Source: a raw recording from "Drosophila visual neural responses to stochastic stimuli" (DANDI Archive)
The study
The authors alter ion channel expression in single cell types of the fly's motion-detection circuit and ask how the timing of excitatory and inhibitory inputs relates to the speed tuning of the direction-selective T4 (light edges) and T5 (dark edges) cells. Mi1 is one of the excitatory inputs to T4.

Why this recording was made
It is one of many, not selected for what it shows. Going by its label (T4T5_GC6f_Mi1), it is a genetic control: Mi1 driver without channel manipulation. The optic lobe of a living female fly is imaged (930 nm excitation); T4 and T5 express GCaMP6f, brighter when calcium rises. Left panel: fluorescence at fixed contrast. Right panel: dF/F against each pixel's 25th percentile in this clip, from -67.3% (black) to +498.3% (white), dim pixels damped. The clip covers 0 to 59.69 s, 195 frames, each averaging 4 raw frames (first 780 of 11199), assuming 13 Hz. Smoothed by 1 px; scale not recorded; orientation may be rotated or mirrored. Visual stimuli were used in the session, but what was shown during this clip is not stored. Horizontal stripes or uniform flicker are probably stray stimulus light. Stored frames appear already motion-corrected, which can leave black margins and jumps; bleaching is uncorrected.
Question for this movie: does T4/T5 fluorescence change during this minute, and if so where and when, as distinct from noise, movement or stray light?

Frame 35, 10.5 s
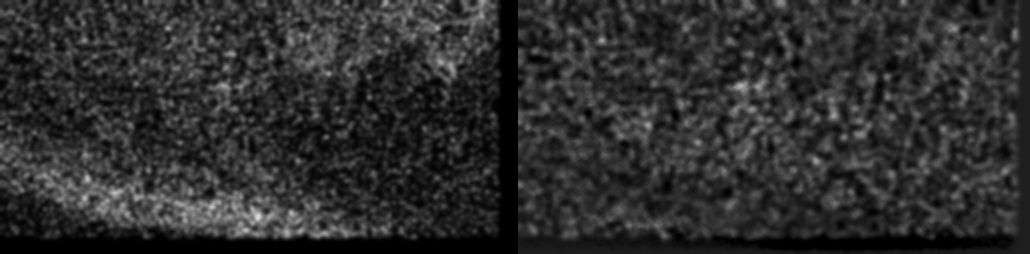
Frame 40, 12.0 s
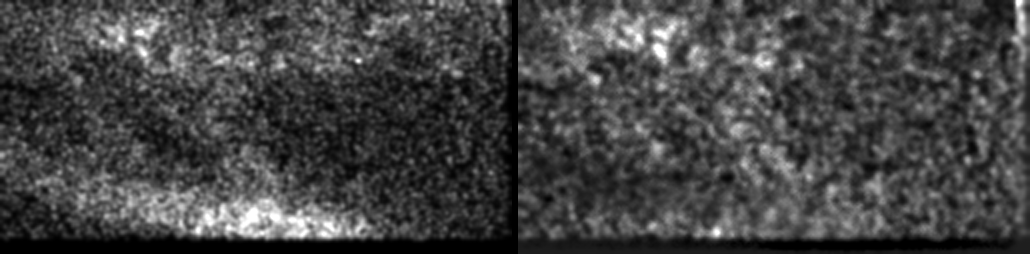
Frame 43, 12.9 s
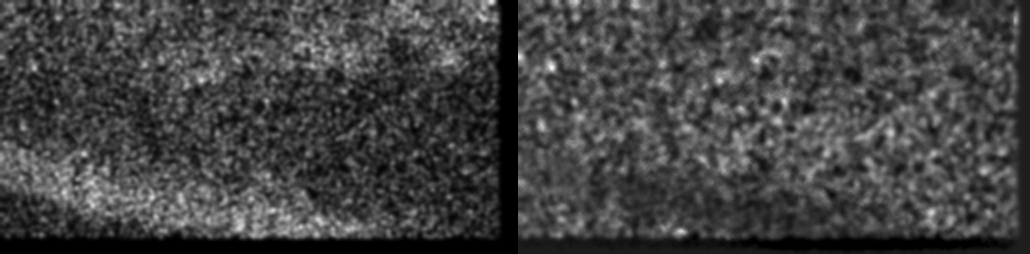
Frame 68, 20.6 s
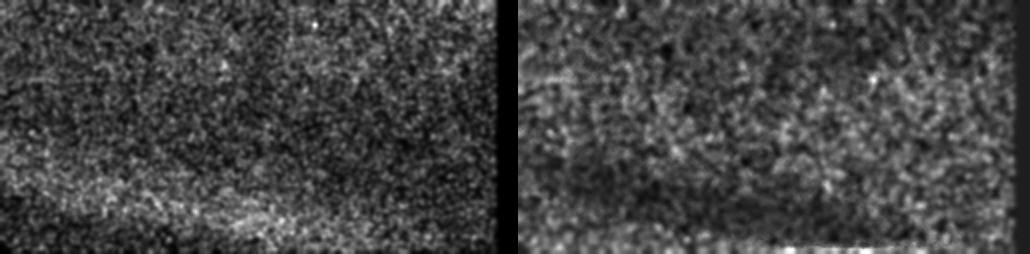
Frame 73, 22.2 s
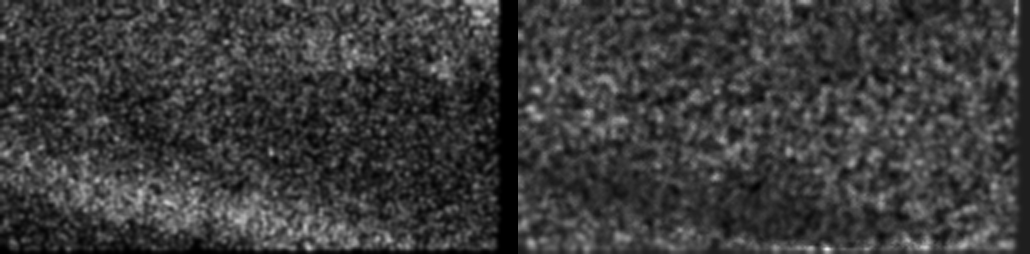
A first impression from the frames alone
Response latency within each stray-light ramp alternates late/early, as if one edge sweeps out and then back. Seen: the background starts to rise at about 9.2 s and 32.6 s, and the band waves run at 11.7-12.9 s and 33.5-35.1 s. That is about 2.5-3.7 s into the first ramp but 0.9-2.5 s into the second. The first ramp takes about 4.8 s to plateau. Reflecting the first wave within that ramp predicts about 1.1-2.3 s for an edge crossing the same receptive fields the opposite way, close to what the second wave does, and the travel along the band does reverse. The falling phases show the same late/early order: terminals respond about 2.7-4 s after the fall starts near 21 s, but about 1.2-2.7 s after it starts near 45 s. Inference: each ramp is the lit area growing or shrinking as an edge sweeps the display, with light and dark edges going one way in the first cycle and the opposite way in the second. The stray light would then act as a built-in stimulus clock, although no stimulus record is stored for this clip. Onset times are approximate, and two cycles could match by chance.

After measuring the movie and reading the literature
Stray light and calcium waves betray reversing edges
In one fly brain movie the stray screen light ramps are lopsided one way in the first cycle and the other way in the second while the calcium wave reverses direction, as expected if light and dark edges swept across the screen one way and then back.

T4 and T5 cells report moving light and dark edges. With no stimulus log, can stray screen light reveal what the fly saw? The decisive tests, the protocol and later cycles, were not available: the source paper could not be opened. What follows is the timing in one movie, with five others as a check on the waves.

In the main movie the background rises and falls twice. The dense band, probably dendrites, lights up in both rises; probable lobula plate terminals also respond in both falls. Responses come 3.1, 3.2, 1.6 and 2.2 s after the 10% point of rise 1, fall 1, rise 2 and fall 2. The reported late/early order is there in four of four complete ramps, though linear fits shrink the contrast.

If an edge crosses the screen and later returns, the second ramp should be the first played backwards. Within a cycle the shapes match directly in two of two pairs; between cycles time reversal fits better in four of four. Resampling background tiles supports three of those four; fall against fall is not significant. Synthetic ramps show that the test separates the two cases.

Calcium light leaking into the background is the serious rival. The measured leak is 2-3%, or about 5-6% with wide error in the corner. Mirroring survives subtraction up to 3%, weakens at 4-5% and fails for rise against rise at 6%. The start and end of the ramps hardly move, so the latency order does not depend on it.

The waves give separate evidence. Along the band, wave 1 runs right to left and wave 2 left to right, and each place's two arrival times add to 46.6 s with little scatter. In other flies, arrival order reverses between rises in four of five and between falls in four of four testable. Fly 3 is the exception: its rises do not reverse. The cut-off third rise repeats the first in five of five. Mirrored stray light could not be shown in any of those five.

Seen, then: lopsided ramps, late/early latencies and a reversing wave. Inferred: light and dark edges sweeping one way and then back. Edge speed, axis and a lag near 0.3 s are untested. Averaging four raw frames blurs times by 0.3 s but cannot create these differences.

The nearest paper opened begins T4/T5 sessions with ON and OFF edges in four directions; another subtracts stimulus bleed-through. The biology is ordinary. What remains is a way to recover a missing stimulus clock, shown in full in one movie.

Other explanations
Calcium fluorescence leaking into the background: real but small, about 0.07 as main cause. Regression gives a 2-3% leak (4.8-5.9±3% in the corner). At 0-3% subtraction the mirror still wins in 4 of 4 pairs; at 4-5% it weakens; at 6% rise-rise reverses (0.059 vs 0.061) and fall 1-rise 2 ties; at 10% 3 of 6 pair comparisons change sign. The 10% and 90% crossings barely move at any subtraction, so the latency order survives.
Uniform luminance ramps: do not explain travelling waves that reverse; about 0.03.
Luminance ramp plus an independent moving pattern: needs coinciding mirrored timings; about 0.06.
Brain movement or registration: drift and a moving black bottom edge exist, but do not explain similar timing in six flies; about 0.01.
Processing: the clip is an excerpt averaged over 4 raw frames (0.31 s) and smoothed by 1 px. That blurs times by about 0.3 s but cannot create 1.5 s latency differences or reverse a wave. The dF/F panel was not used. No projection is stated.
Chance from two cycles in one movie: cannot be excluded for the latency alternation on its own; about 0.05.

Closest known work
PMC13211874 (passages opened), nearest: T4/T5 recordings 'always started by showing ON and OFF edges moving into four directions' for ROI selection, at 20°/s. Same: cells, stimulus kind, place at recording start. Differs: other authors and no stray-light clock.
PMC6823504 (passages opened): 'mild bleed-through from the visual stimulus was subtracted'. Same: stray stimulus light is recognised. Differs: treated as nuisance.
PMC5582866 (abstract in search results only): T4 answers brightness increments, T5 decrements, four direction subtypes. Same: explains the light-edge and dark-edge responses. Differs: no stray light.
PMC8371135 (passages opened): receptive fields of T5 inputs; nothing on this point.
Left as new: only the use of mirrored stray light with reversed waves to recover stimulus direction in this recording.

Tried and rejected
Piecewise-linear ramp fits: ramps are not linear, and the latency contrast shrinks. Backgrounds in the other five flies: calcium bumps or noise, mirror scores mixed, many against mirroring, not counted as support. Block-wise arrivals in the main movie: terminals and band mixed; the rise-1 gradient with x was +0.35, opposite to the band-only result, although the paired rise-1/rise-2 rho was -0.63. In the main movie the mid patch favours no mirroring for fall-fall (0.056 vs 0.060), and a wide corner patch slightly favours mirroring within cycle 1 (+0.005), against the reading. Third rise versus second in fly 3 is rho +0.38 and fly 2 +0.28, also against simple reversal. The last literature search was refused, so opposite-direction delay-cancelling methods were not checked.

